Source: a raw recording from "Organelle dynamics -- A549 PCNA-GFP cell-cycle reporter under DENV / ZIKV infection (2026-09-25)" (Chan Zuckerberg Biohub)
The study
An imaging collection rather than a test of one stated claim. Live A549 human lung adenocarcinoma cells, endogenously tagged with PCNA-GFP, were left uninfected (well C2) or infected at MOI 5 with Dengue (C3) or Zika virus (C4), 33 fields per condition. They were seeded at 70,000 cells per well and imaged in 3D on the mantis label-free and light-sheet microscope.

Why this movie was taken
It is one of the Zika fields (well C4), to be compared with uninfected and Dengue fields shown at the same scale, timing and fixed contrast. It was not chosen for its content and may be uneventful. Left: PCNA-GFP fluorescence (white), a cell-cycle reporter that marks DNA replication foci in S phase. Right: label-free phase of the same field, one plane. There are 91 frames, 30 min apart, from 3 to 48 h after infection; 0.227 µm per pixel. Fluorescence is a projection that may not span the cells' whole depth, with gamma 0.55; the brightest parts can saturate. Bleaching, drift and focus are uncorrected. No channel reports which cells are infected, and fields of one well can overlap, so they are not independent replicates.

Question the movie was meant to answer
What happens to the PCNA signal, and to the number, shape and behaviour of the cells, between 3 and 48 h after Zika virus was added, if anything changes?

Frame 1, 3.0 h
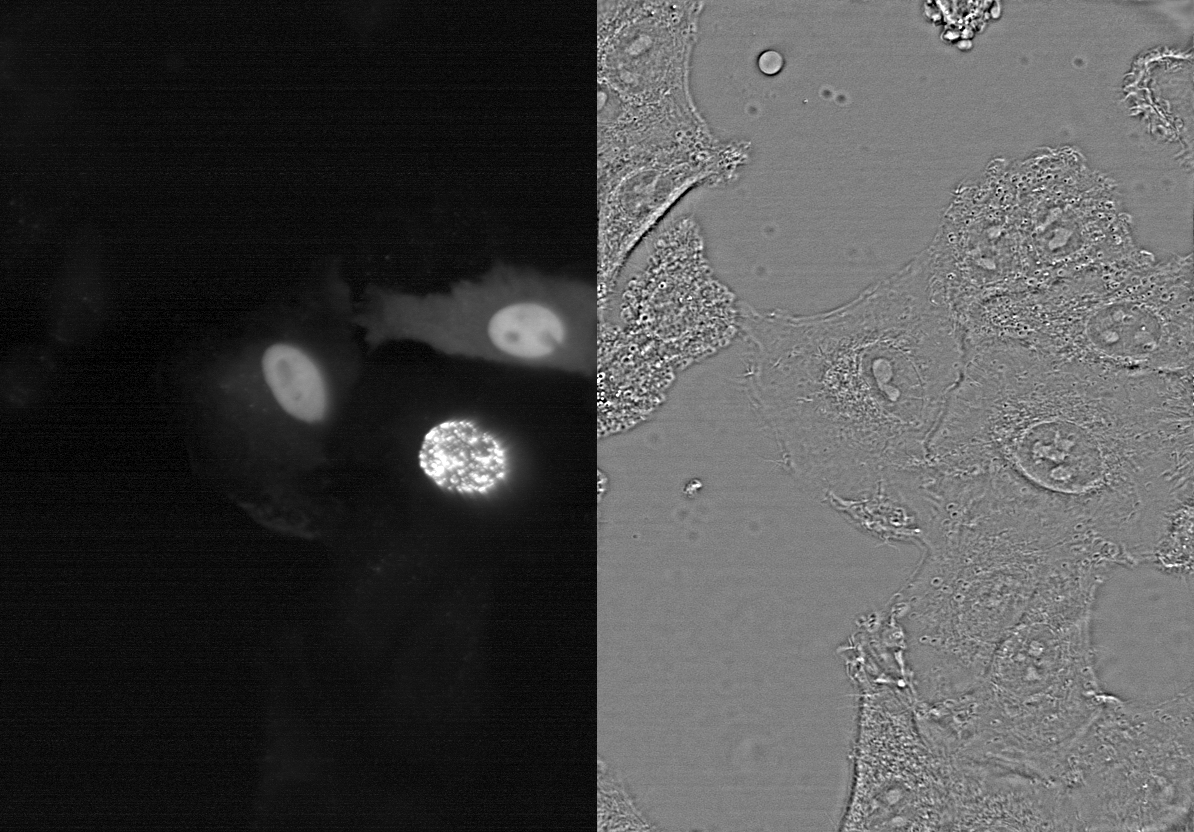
These A549 cells form a flat, patchy epithelial sheet with bare substrate between the islands. PCNA is the sliding clamp that encircles DNA and tethers polymerases, so PCNA-GFP spreads evenly through the nucleus in G1 and G2 and gathers into foci at replication factories during S phase. Zika virus, by contrast, copies its RNA on remodelled ER membranes in the cytoplasm. The experiment asks whether infection disturbs the host cycle, division, shape or survival. In other work, flavivirus RNA and protein become abundant only after many hours, so at 3 h the virus is probably still entering or beginning translation.

Only three nuclei carry clear PCNA-GFP, although phase shows many more cells, so the reporter samples a minority of them. One nucleus is packed with bright, coarse foci and is replicating its DNA, probably in mid S phase or later. The other two hold smooth nucleoplasmic PCNA that spares the nucleoli, which fits G1 or G2; one of these cells also has obvious cytoplasmic signal. Most cells are well spread with distinct nucleoli, while some are densely granular and a couple at the field's edge look compact. These features cannot identify infected cells, and this frame serves as the baseline.

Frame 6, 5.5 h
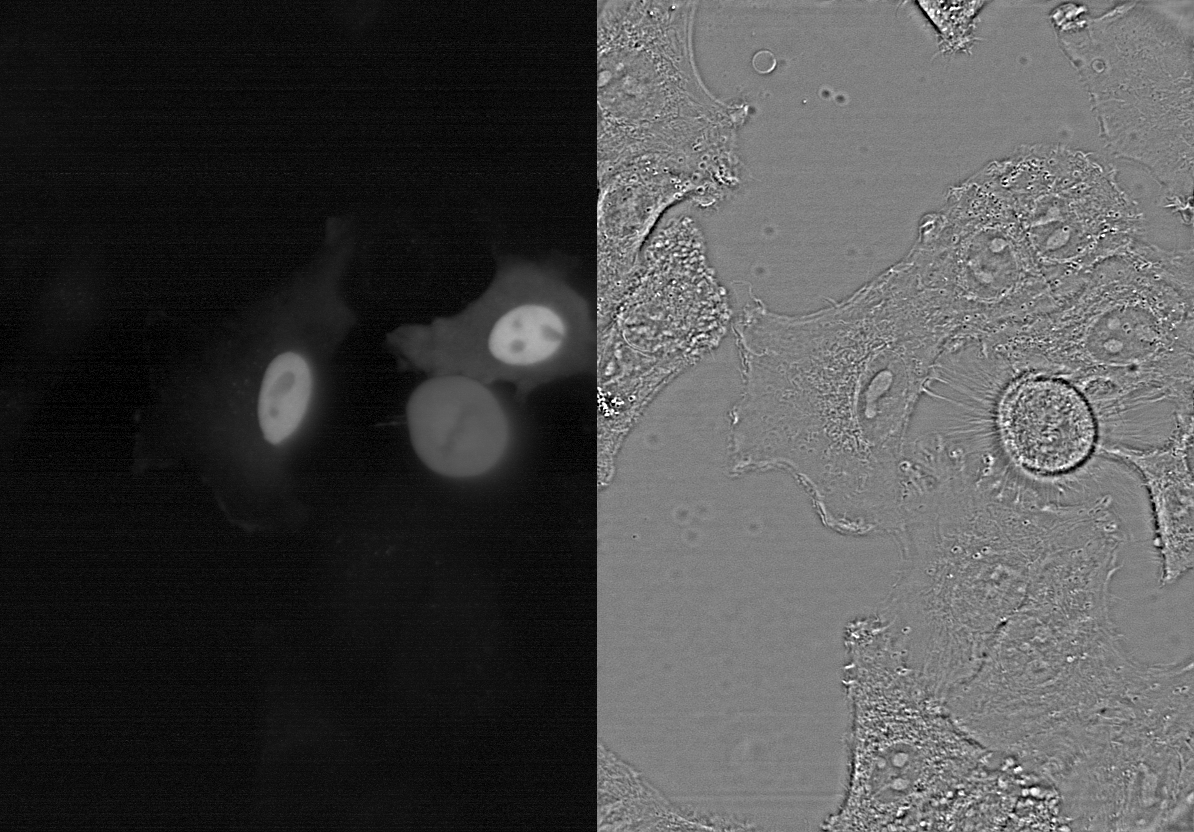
The replicating cell has finished S phase, crossed a short G2 and entered mitosis. Its PCNA foci thinned to scattered spots by 3.5 h and were almost gone by 4.0 h, as clamps came off completed DNA. The earlier "mid S or later" is therefore best narrowed to late S. The nucleus then held smooth PCNA until 5.0 h, giving a G2 of roughly an hour. By 5.5 h its envelope has broken down: PCNA fills the rounded cell, diluted and dimmer, except for a dark central band that is probably the metaphase plate, since condensed chromosomes exclude PCNA. Retraction fibres still anchor the cell where it was spread.

A cell at the lower edge, without clear PCNA signal, rounded up at 4.5 h and has since lost that shape, probably by dividing. The other two labelled nuclei stay free of foci, while one of these cells advances a ruffling lamella over bare substrate. So Zika exposure has not stopped S-phase completion or mitotic entry here, though this cell's infection status is unknown.

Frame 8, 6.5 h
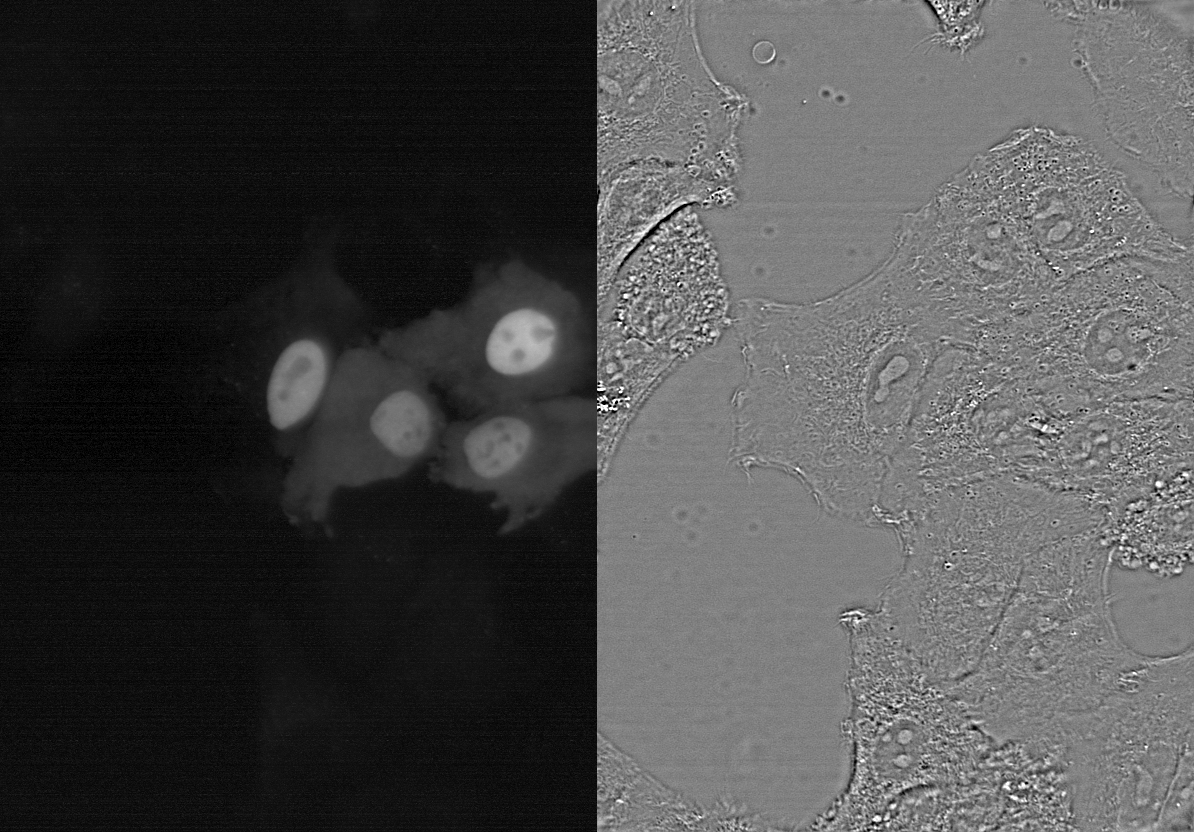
The labelled mitotic cell has divided, and both daughters are re-entering interphase. By 6.0 h they lay on opposite sides of the dark band, confirming it as the metaphase plate. Anaphase and most or all of cytokinesis therefore took under 30 min. Their nuclei were small and irregular, one kidney-shaped, yet already held more PCNA than the cytoplasm, so envelopes had re-formed and import had resumed. Blebs studded their margins, probably where the actomyosin cortex was relaxing and re-attaching to the membrane during respreading.

By 6.5 h the blebs are gone and both daughters are flat, with ragged lamellae. Their nuclei have rounded up and show several small PCNA-poor patches, probably nucleoli reassembling before they fuse. No foci are present, as expected in early G1. The nuclei are dimmer than their neighbours', probably because the daughters shared one PCNA pool and some remains cytoplasmic.

The older labelled nuclei still lack foci, and the ruffling lamella has quietened. At the right edge, a neighbour without clear PCNA signal has become compact and granular; the cause is unclear.

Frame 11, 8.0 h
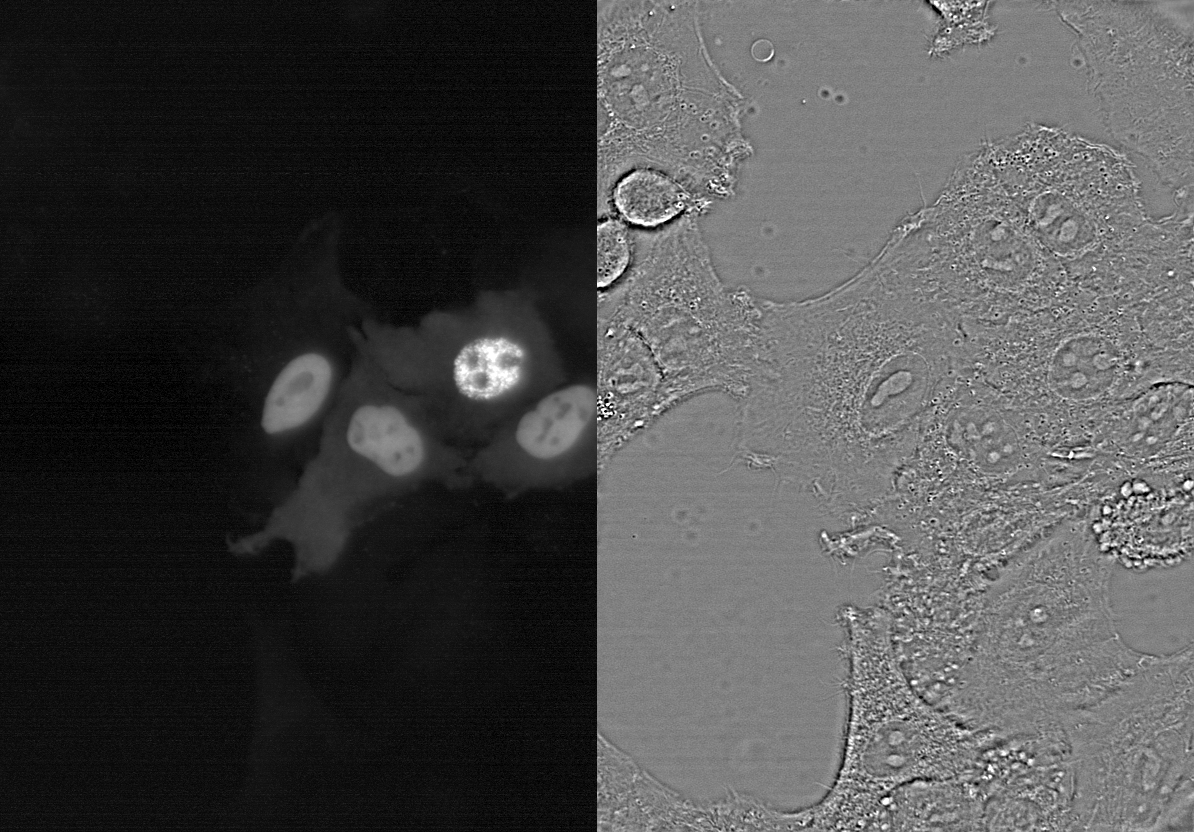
The cell bordering the daughters has crossed from G1 into S phase, so of the "G1 or G2" offered earlier, it was in G1. Faint PCNA speckles appeared in its smooth nucleus at 7.0 h, then bright, crowded foci filled it outside the nucleoli by 7.5 h and persist now. Origins across the genome are probably firing together, and clamps loaded at their forks draw PCNA out of the free nucleoplasmic pool. The other older labelled nucleus stays smooth, so its phase remains open.

Both daughters remain free of foci, consistent with G1, while their nuclei enlarge as import and chromatin decondensation probably continue. One extends a ruffling lamella over bare substrate.

Two cells without clear PCNA signal also divided. One below the daughters rounded on retraction fibres at 7.0 h, split by 7.5 h and has respread; one at the left edge rounded at 7.5 h and is now a rounded pair. S-phase entry and division therefore continue in this exposed field. The granular cell at the right edge remains compact and now has coarse bleb-like margins, so it may be dying.

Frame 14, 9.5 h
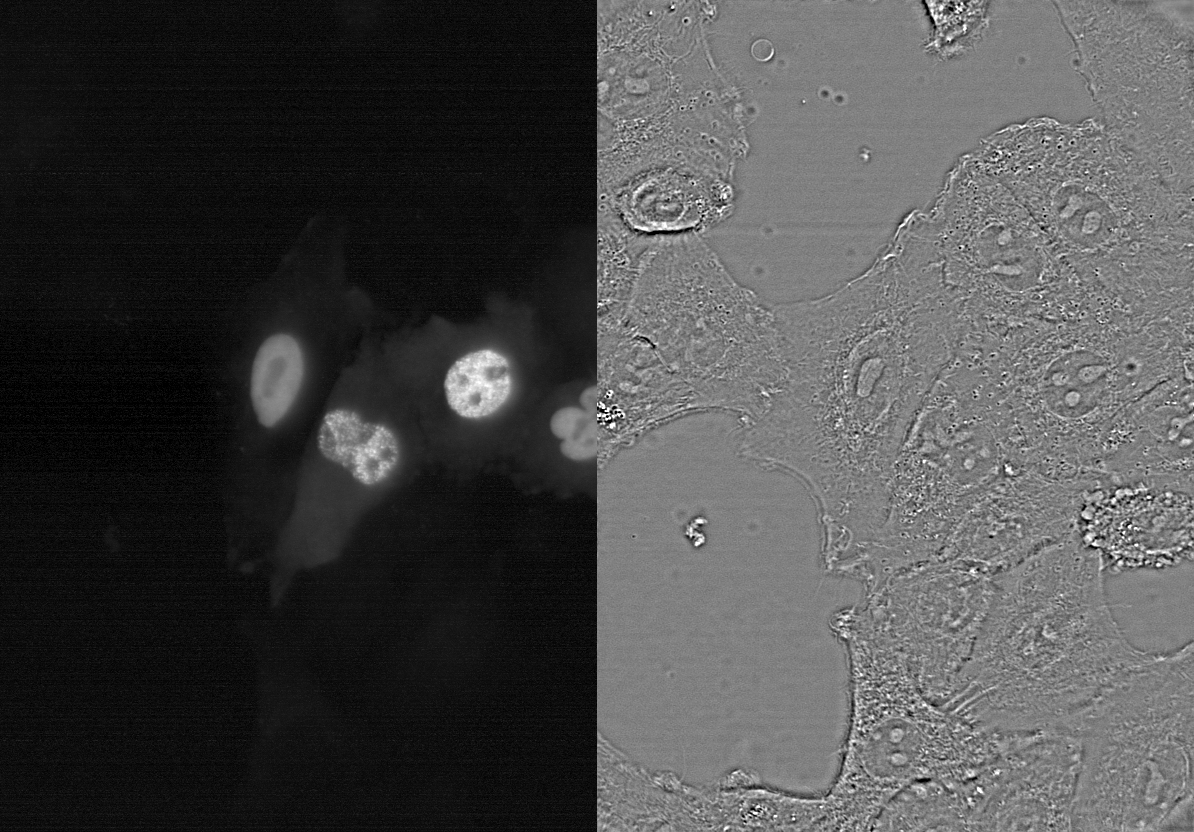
One daughter of the earlier division has already begun S phase. Its lobed nucleus was smooth at 9.0 h and by 9.5 h is filled with PCNA speckles that spare the nucleoli, as clamps load at newly fired origins. G1 therefore lasted only about 3.5 h, perhaps because the mother passed on enough mitogenic signal and cyclin/CDK activity to keep the daughter committed. Its sister, partly beyond the field edge, remains smooth, so the two are not synchronous. A narrow bright structure between them, probably the midbody bridge, was visible until 8.5 h and then lost, which fits late abscission.

The neighbour that entered S at 7.5 h is still replicating, but its foci look finer and more even. The elongated nucleus stays smooth, while its cell advances over bare substrate; beside it, the replicating daughter's ruffling lamella narrows to a tapered tail.

The left-edge mitotic pair is flattening back into the sheet. The granular right-edge cell remains compact and beaded, its fate unresolved.

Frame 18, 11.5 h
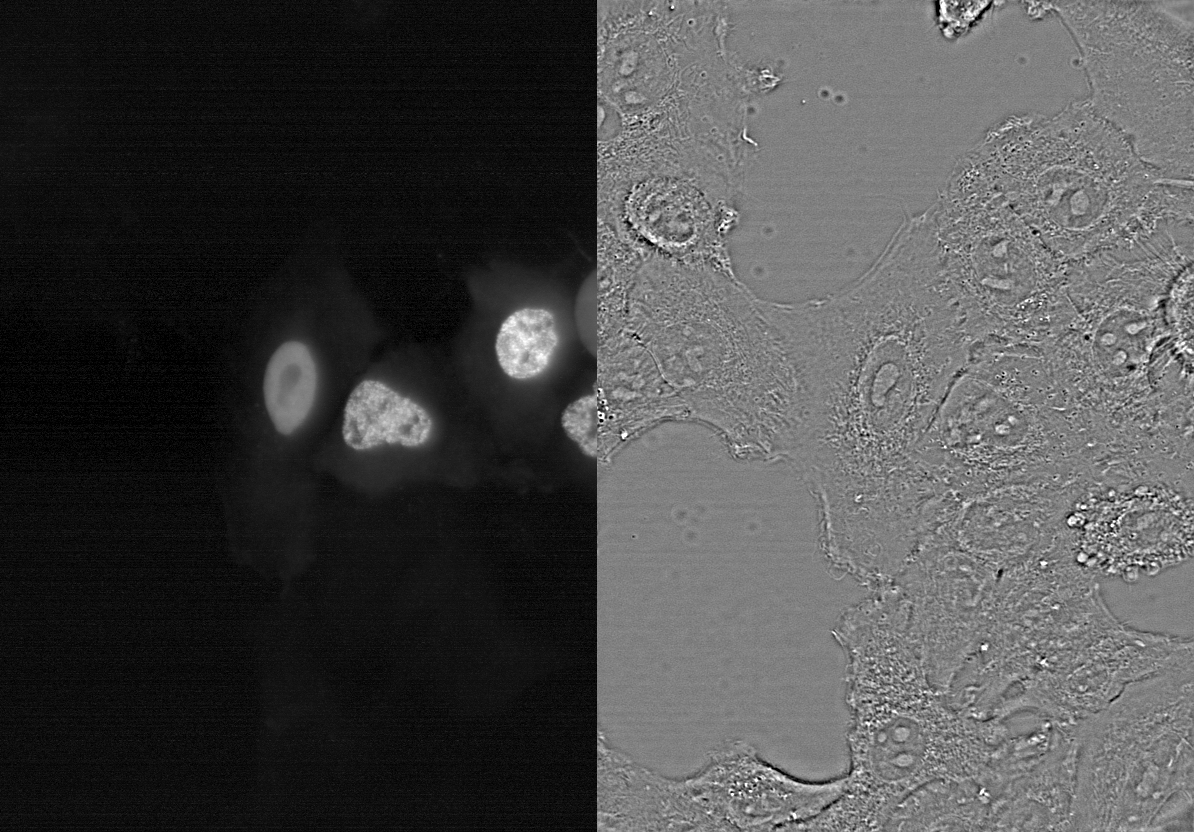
The second daughter has now followed its sister into S phase: its lobed nucleus at the field edge was smooth at 9.5 h and filled with PCNA foci by 10.0 h. The sisters therefore differ by only about 30 min in G1 length, which fits a shared inheritance of CDK activity. Both are still replicating, as is their neighbour, now about 4 h into S phase. The first daughter has withdrawn its tail, and its nucleus has become less deeply notched, probably as tension from the cytoskeleton shifted.

Below them, a cell with barely detectable signal rounded up on retraction fibres at 10.0 h, was respreading with blebbed margins by 10.5 h, and has since flattened into the gap, consistent with another quick division. At 11.5 h a cell entering at the right edge has rounded on radiating fibres with diffuse PCNA, so it is probably in mitosis.

The elongated nucleus has stayed smooth for 8.5 h, making a prolonged G1 or quiescence more likely than G2. The granular, beaded cell persists.

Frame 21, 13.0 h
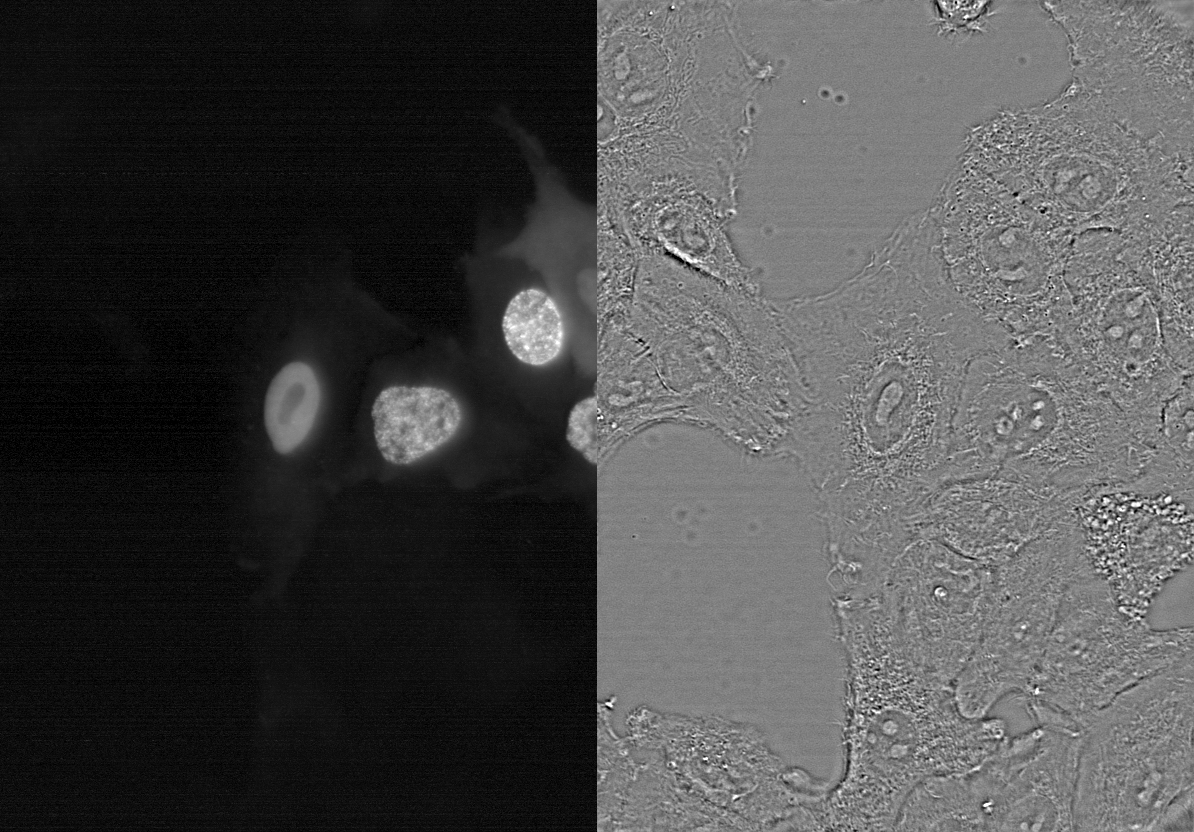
The labelled cell entering beside the sheet has left mitosis, confirming the earlier reading. Its rounded edge gave way to a blebbed margin by 12.0 h and a ragged lamella by 12.5 h, and by 13.0 h it sends a long, tapering protrusion past its neighbours. A small nucleus is now only slightly brighter than the cytoplasm, so its envelope has probably re-formed and PCNA import is under way. Any sister lies outside the field.

The neighbour, about 5.5 h into S phase, is changing its replication pattern. Its fine, even signal has sharpened into discrete bright puncta, many along the nuclear rim, which fits a shift from early euchromatin to later-replicating peripheral heterochromatin. The first daughter's nucleus has lost its notch and enlarged, with finer, dense foci consistent with earlier S. The elongated nucleus is still free of foci at 10 h.

The granular right-edge cell briefly showed a clear nucleus and nucleoli at 12.5 h and has become more angular. It remains attached, which weakens the idea of imminent death.

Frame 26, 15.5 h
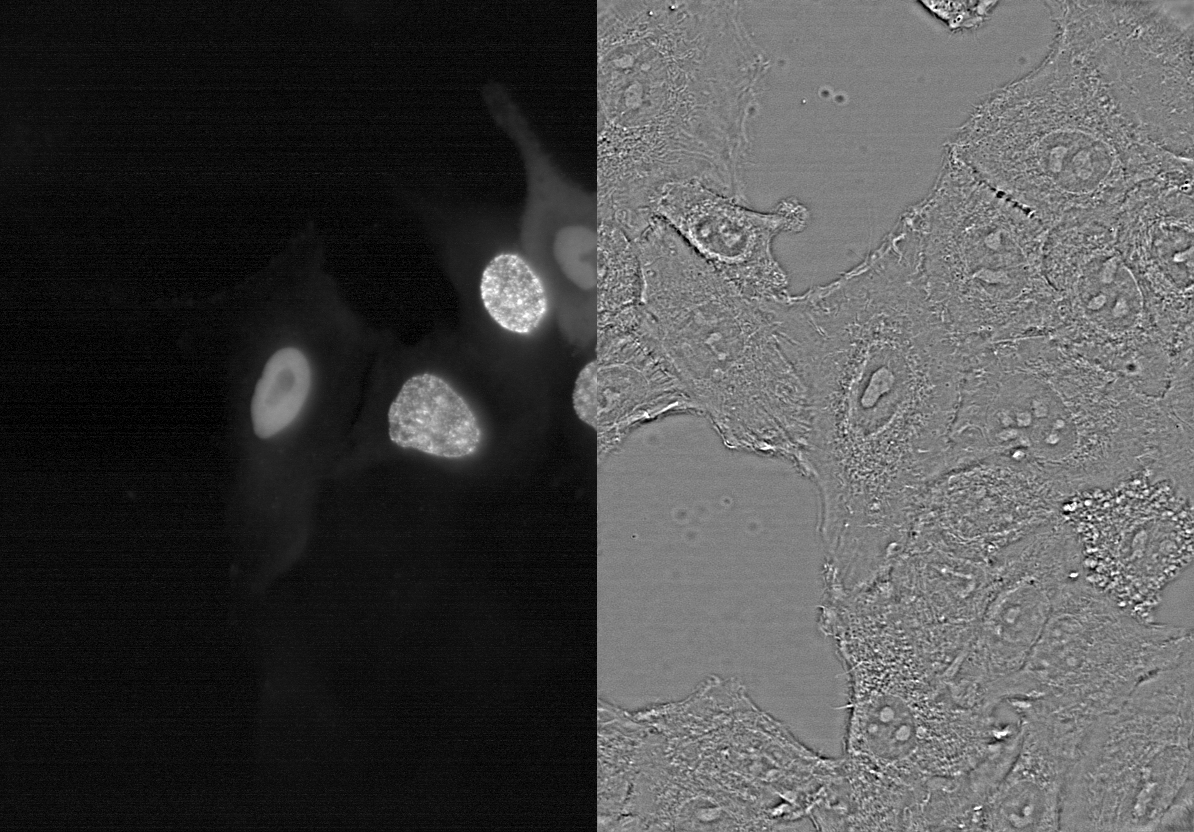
DNA replication is advancing in all three S-phase nuclei, and none has finished. The neighbour, now about 8 h into S, keeps its bright puncta and rim foci, which supports mid-to-late replication of peripheral heterochromatin. The first daughter, 6 h in, has begun to gather its fine PCNA signal into brighter clusters and a thin rim, so it is probably approaching the same transition.

The recently divided cell at the sheet's edge is rebuilding its interphase nucleus. PCNA there has risen clearly above the cytoplasmic level, remains smooth and spares a nucleolus, as expected from continued import in early G1. Its long protrusion persists. The elongated nucleus is still without foci at 12.5 h, strengthening prolonged G1 or quiescence.

No new division is evident. Sheet margins instead remodel: a compact upper-left cell pushes a ruffling, blunt protrusion into the bare gap from 14.0 h, and the lower-left cells advance. The granular cell stays attached, with no sign of virus-specific damage elsewhere.

